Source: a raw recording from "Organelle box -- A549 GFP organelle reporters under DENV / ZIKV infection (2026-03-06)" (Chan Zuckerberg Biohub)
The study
Live human A549 lung adenocarcinoma cells, each well carrying one GFP-tagged organelle marker (six markers in all), were imaged in 3D on a spinning-disk confocal. There were two uninfected replicate wells, one Dengue-virus well and one Zika-virus well per marker. The collection allows organelles and cell shape to be compared across these conditions over time.

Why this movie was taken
It is one uninfected control field (well B6) among 34 listed fields with this marker (17 uninfected, 9 Dengue, 8 Zika), and was not chosen for what it shows. Left: GFP-tagged PEX3, a peroxisome marker, as a maximum projection that may not span the cells' whole depth; gamma 0.7, fixed contrast, and the brightest parts can saturate. Right: label-free phase of the same field, one plane. There is no nuclear or infection channel. Four frames, at 0, 6, 12 and 18 h after the first; filming began a few hours after virus was added to the infected wells. Scale: 0.353 µm per pixel; fluorescence is reduced in size. Cells can move, divide or detach unseen between frames. Bleaching, drift and focus are not corrected.

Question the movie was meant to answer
Without virus, what do the number, shape and arrangement of the cells and the distribution and brightness of the PEX3 signal look like over 18 h, and does any of it change?

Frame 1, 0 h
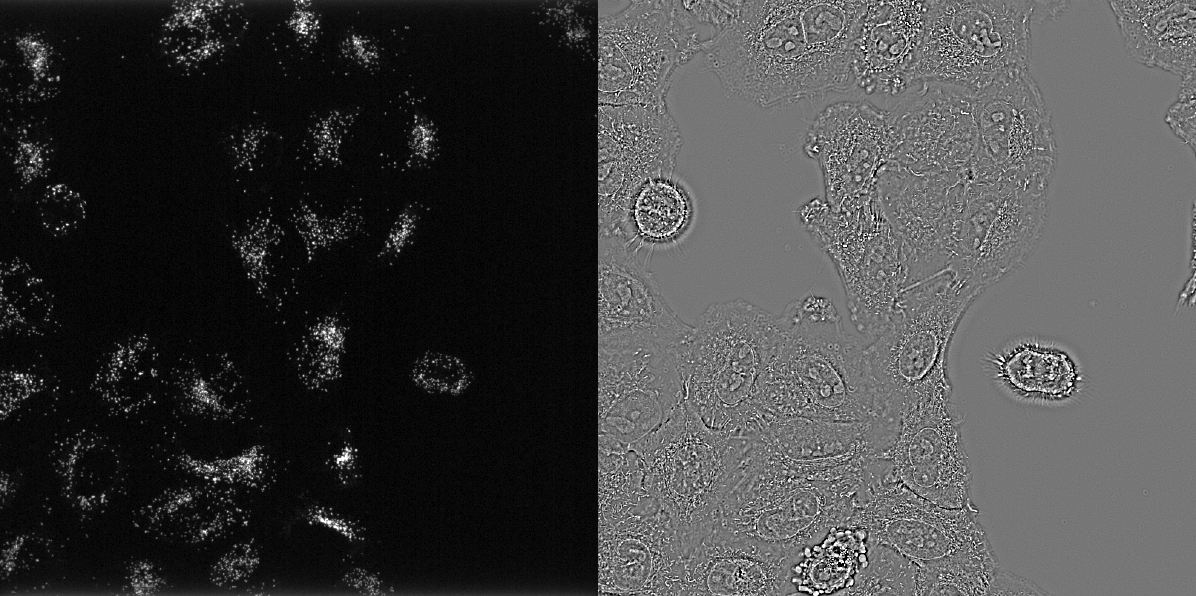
These A549 cells carry GFP on PEX3, a peroxisomal membrane protein that anchors PEX19 so newly made membrane proteins can be inserted. Each punctum therefore marks a peroxisome or a tight group of them. In mammalian cells, peroxisomes shorten very-long-chain fatty acids, help make ether lipids and break down hydrogen peroxide; they also carry MAVS, an antiviral signalling adaptor. Other work shows that flavivirus capsid binds PEX19 and lowers peroxisome number, although for Zika capsid the loss appears not to depend on that binding (PMC8874546). This virus-free field shows how much the population varies through growth, movement and division alone.

At 0 h most cells are flat and joined in epithelial sheets covering a little over 60% of the substrate, with room to spread, and phase resolves their nuclei and nucleoli. Peroxisomes are mostly discrete puncta that avoid the nucleus. Many cells gather them on one side of it, probably along microtubules near the centrosome, while others scatter them widely; the densest clusters may partly reflect cell thickness in the projection.

Two rounded cells keep thin retraction fibres. The isolated one is almost certainly in anaphase: it has lengthened, and two parallel chromosome plates about 8 µm apart show in phase. Its peroxisomes ring the spindle, and those of the other rounded cell, probably also mitotic, lie just under the surface, as if spindle and chromosomes exclude them. A blebbing cell low in the sheet still shows a nuclear outline, which fits a dying or detaching cell better than one in mitosis.

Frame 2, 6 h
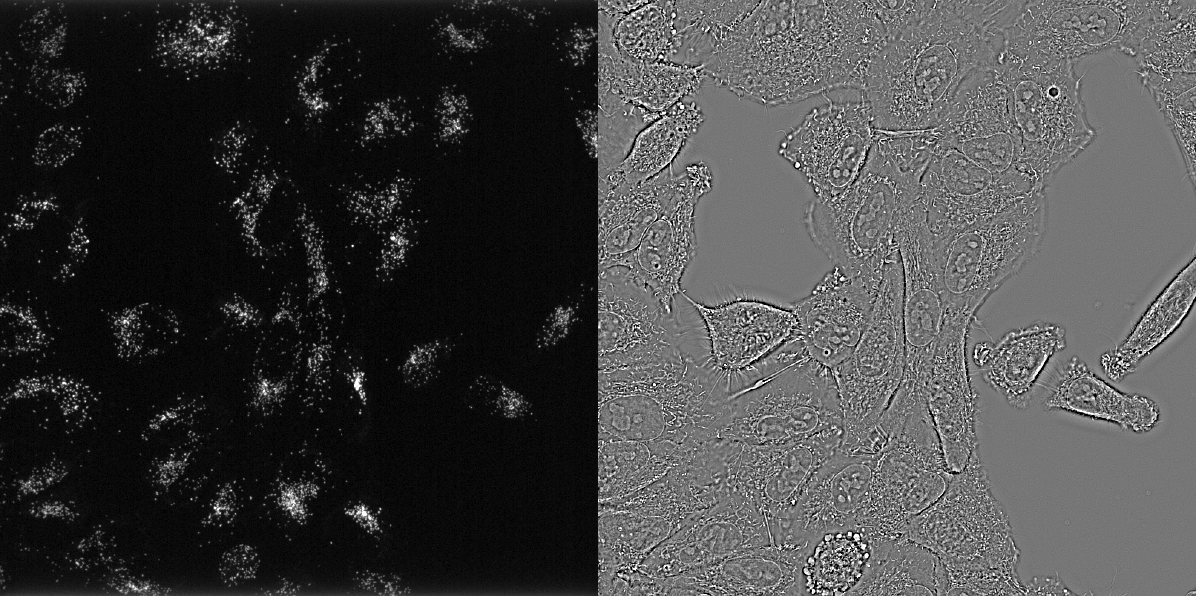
The A549 population is dividing and rearranging, and its peroxisomes follow each cell's shape. Where the anaphase cell stood, two smaller cells now lie side by side on open substrate, each with its own PEX3 cluster beside the nucleus. They are very probably its daughters, and their PEX3 signals match to within about 10%, so the peroxisomes seem to have been shared nearly evenly. The rounded cell by the left sheet has also gone, and a pair of cells with touching nuclei lies near its place, though division there is less certain.

Migration adds cells too. An elongated cell with its own peroxisome cluster now reaches into the right-hand open area from beyond the field edge, where only a fringe of cell margin showed before.

In the central sheet, several cells have become narrow and closely packed, and their puncta now spread along the long axis, probably because microtubules and cytoplasm realigned. A cell with retraction fibres now borders the left gap.

The blebbing cell, or another in its place, is still rounded and no longer shows a clear nuclear outline. If it is the same one, six hours is long for mitosis, favouring death or arrest. PEX3 puncta elsewhere remain discrete, with unchanged typical brightness.

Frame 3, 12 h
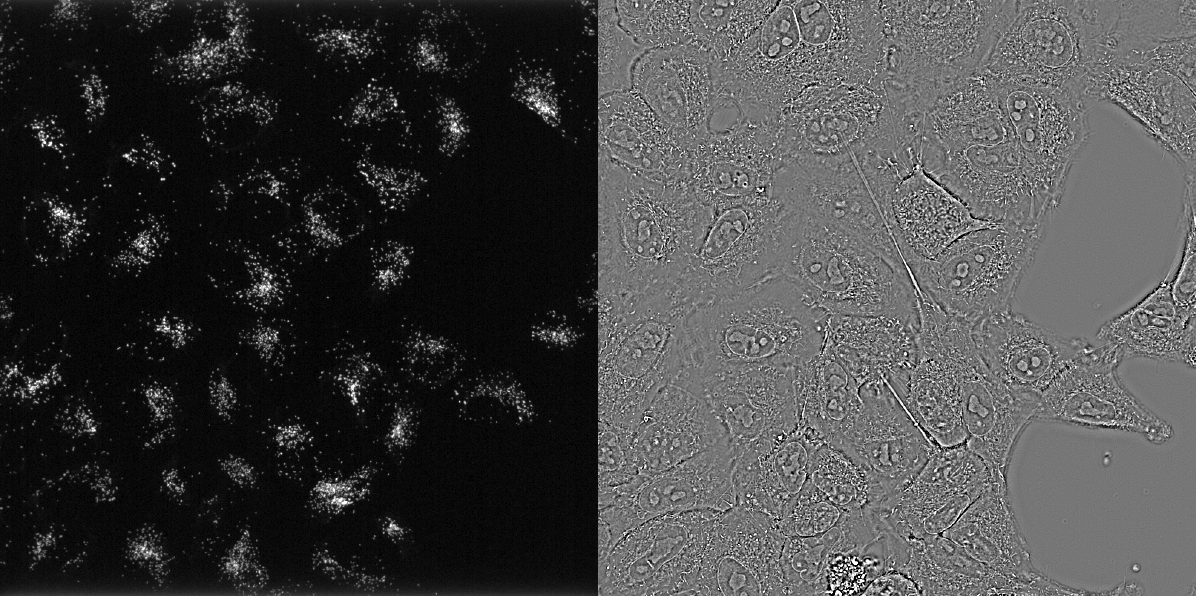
The A549 cells have closed the gap between the left and central sheets. Nucleated cells and their PEX3 clusters now occupy what was open substrate, apart from one small oval that is probably its last remnant, and only the right-hand side remains widely bare. Cover has risen from about three quarters to about 84% of the field. Spreading and migration from both margins, probably driven by actin-rich lamellipodia, could fill this space, with more cells from division and from beyond the field.

The narrow central cells have mostly given way to broader, polygonal ones, and their elongated peroxisome tracts to clusters beside nuclei. This suggests the earlier alignment was a temporary response to crowding or traction, although those central cells cannot be followed individually. Some others can: a right-margin cell with a distinctive oval nucleus keeps its peroxisomes on the side facing open substrate. The probable daughters, or cells in their place, now connect to the sheet, and one, still extending a blunt ruffled tip, helps bridge toward a cell at the right-hand edge.

The blebbing cell's site now holds an irregular granular mass, further favouring death; PEX3 puncta overlapping it could belong to a neighbour. Elsewhere, peroxisomes remain discrete and similarly bright, so this remodelling occurs without obvious peroxisome loss.

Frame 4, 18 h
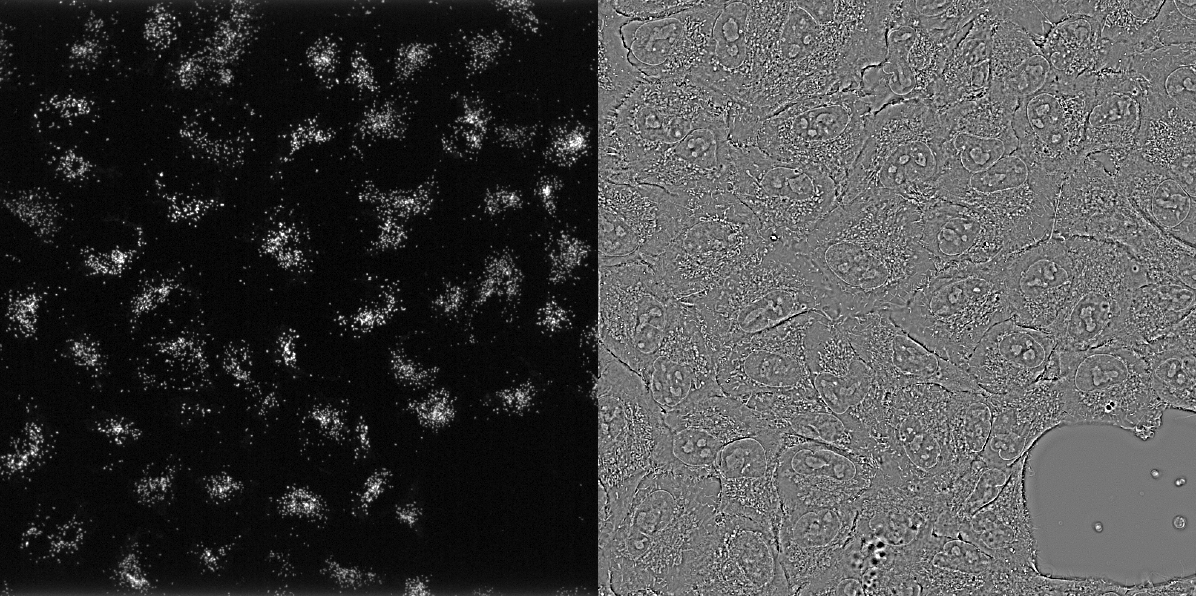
The A549 cells are approaching a continuous epithelial sheet, now covering about 94% of the field. Cells with nuclei and their own PEX3 clusters fill the upper right, where the bridge of probable daughters has merged with neighbours, leaving one main bare patch at lower right. Most of its margin is smooth and curved, which would fit tension along a contractile actin edge, but one ruffled tip still protrudes into it where the daughter's tip was, so crawling probably continues there. Division and entry from outside the field could both have supplied cells, but no clearly mitotic cell is visible in this frame.

Peroxisomes in the newly covered area form the same discrete, mostly one-sided perinuclear clusters as elsewhere. The recognisable former margin cell still holds its cluster on the same side of the nucleus although neighbours now adjoin it there, so this arrangement can outlast the free edge. A few cells carry dimmer puncta beside brighter neighbours, probably from uneven expression or depth.

The granular mass has shrunk to a few vesicle-like bodies, consistent with a dying cell breaking up. Over 18 h, resolvable puncta rise by about two thirds, roughly in step with cell number, while their typical spacing and brightness barely change. The population thus grows mainly into free space without peroxisome loss or clumping, so infected fields are best compared at similar cover and density.

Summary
A549 cells spread and divide until they meet their neighbours, and their peroxisomes, marked by PEX3, are rearranged as each cell changes shape. At 0 h, epithelial sheets bordered open substrate, and most peroxisomes were discrete puncta outside the nucleus, often gathered on one side. Two rounded cells carried theirs mainly at the periphery; the isolated one was almost certainly in anaphase, with two chromosome plates, and the other was probably mitotic. By 6 h, the isolated one had been replaced by two smaller cells with nearly equal PEX3 signal, so peroxisomes were very probably passed to both daughters, and another cell had moved in from beyond the right edge. Narrow central cells had puncta drawn out along their length, probably on microtubules. By 12 h, cells had closed the left-hand gap, and broader cells with perinuclear clusters occupied most of the centre. By 18 h, a nearly continuous sheet left one main bare patch at lower right. Division, entry from outside, and probably spreading and migration within the field supplied this cover. Meanwhile, one blebbing cell, if it is the same one, broke down to vesicle-like remnants.

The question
The movie answers this partly. Cell number clearly rises: visible nuclei go from roughly 30 at 0 h to a little over 50 at 18 h, counted by eye and including cells cut by the edge. Cover rises from about 63% to 75%, 84% and 94%, so most of the growth fills free space and density increases only modestly. Cells change from sheets with open margins to a nearly continuous polygonal layer, with elongated cells mainly at 6 h. PEX3 stays punctate and largely perinuclear, and neither punctum spacing nor cluster size shows a steady trend. Resolvable puncta rise from about 1,290 to 2,120, or about 46 to 51 per 1,000 µm² of covered area, and typical brightness is steady or very slightly higher. Three other uninfected fields behave similarly. Bleaching and focus are uncorrected, and crowded puncta are undercounted, so true peroxisome number per cell, most lineages and the share of new cells from each source remain unresolved.

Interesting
1. The probable daughters at 6 h have similar PEX3 clusters, with 38 and 36 resolvable puncta and total signals within about 10%. In HEK293 and HeLa cells, peroxisomes gather at the spindle poles and are shared equally (PMC2633614); here the anaphase cell shows them around the spindle without obvious polar clusters, so even dispersal may do the same job. Confidence is high for division and moderate for near-equal sharing in this one pair. Imaging every few minutes with DNA and spindle markers and counting puncta in 3D would test this.

2. The rounded, blebbing cell low in the sheet still has discrete PEX3 puncta at 6 h, before the granular mass at 12 h. Peroxisomal membranes may outlast early cell death. Confidence is low to moderate, because arrest or replacement by another cell is possible. Annexin V, a caspase reporter and frequent imaging would help.

3. Long, straight fibres cross or join cells in the central sheet at 12 h, the longest about 60 µm, without an obvious matching row of puncta. Shorter ones appear elsewhere in the sheets at 0 and 6 h, and the 12 h pair is gone by 18 h, so these are not permanent marks on the substrate. They could be retraction fibres, tense membrane folds or intercellular bridges. Confidence is high that they are present and low about their identity. Actin, tubulin and membrane labels, with laser cutting to test tension, could distinguish these.

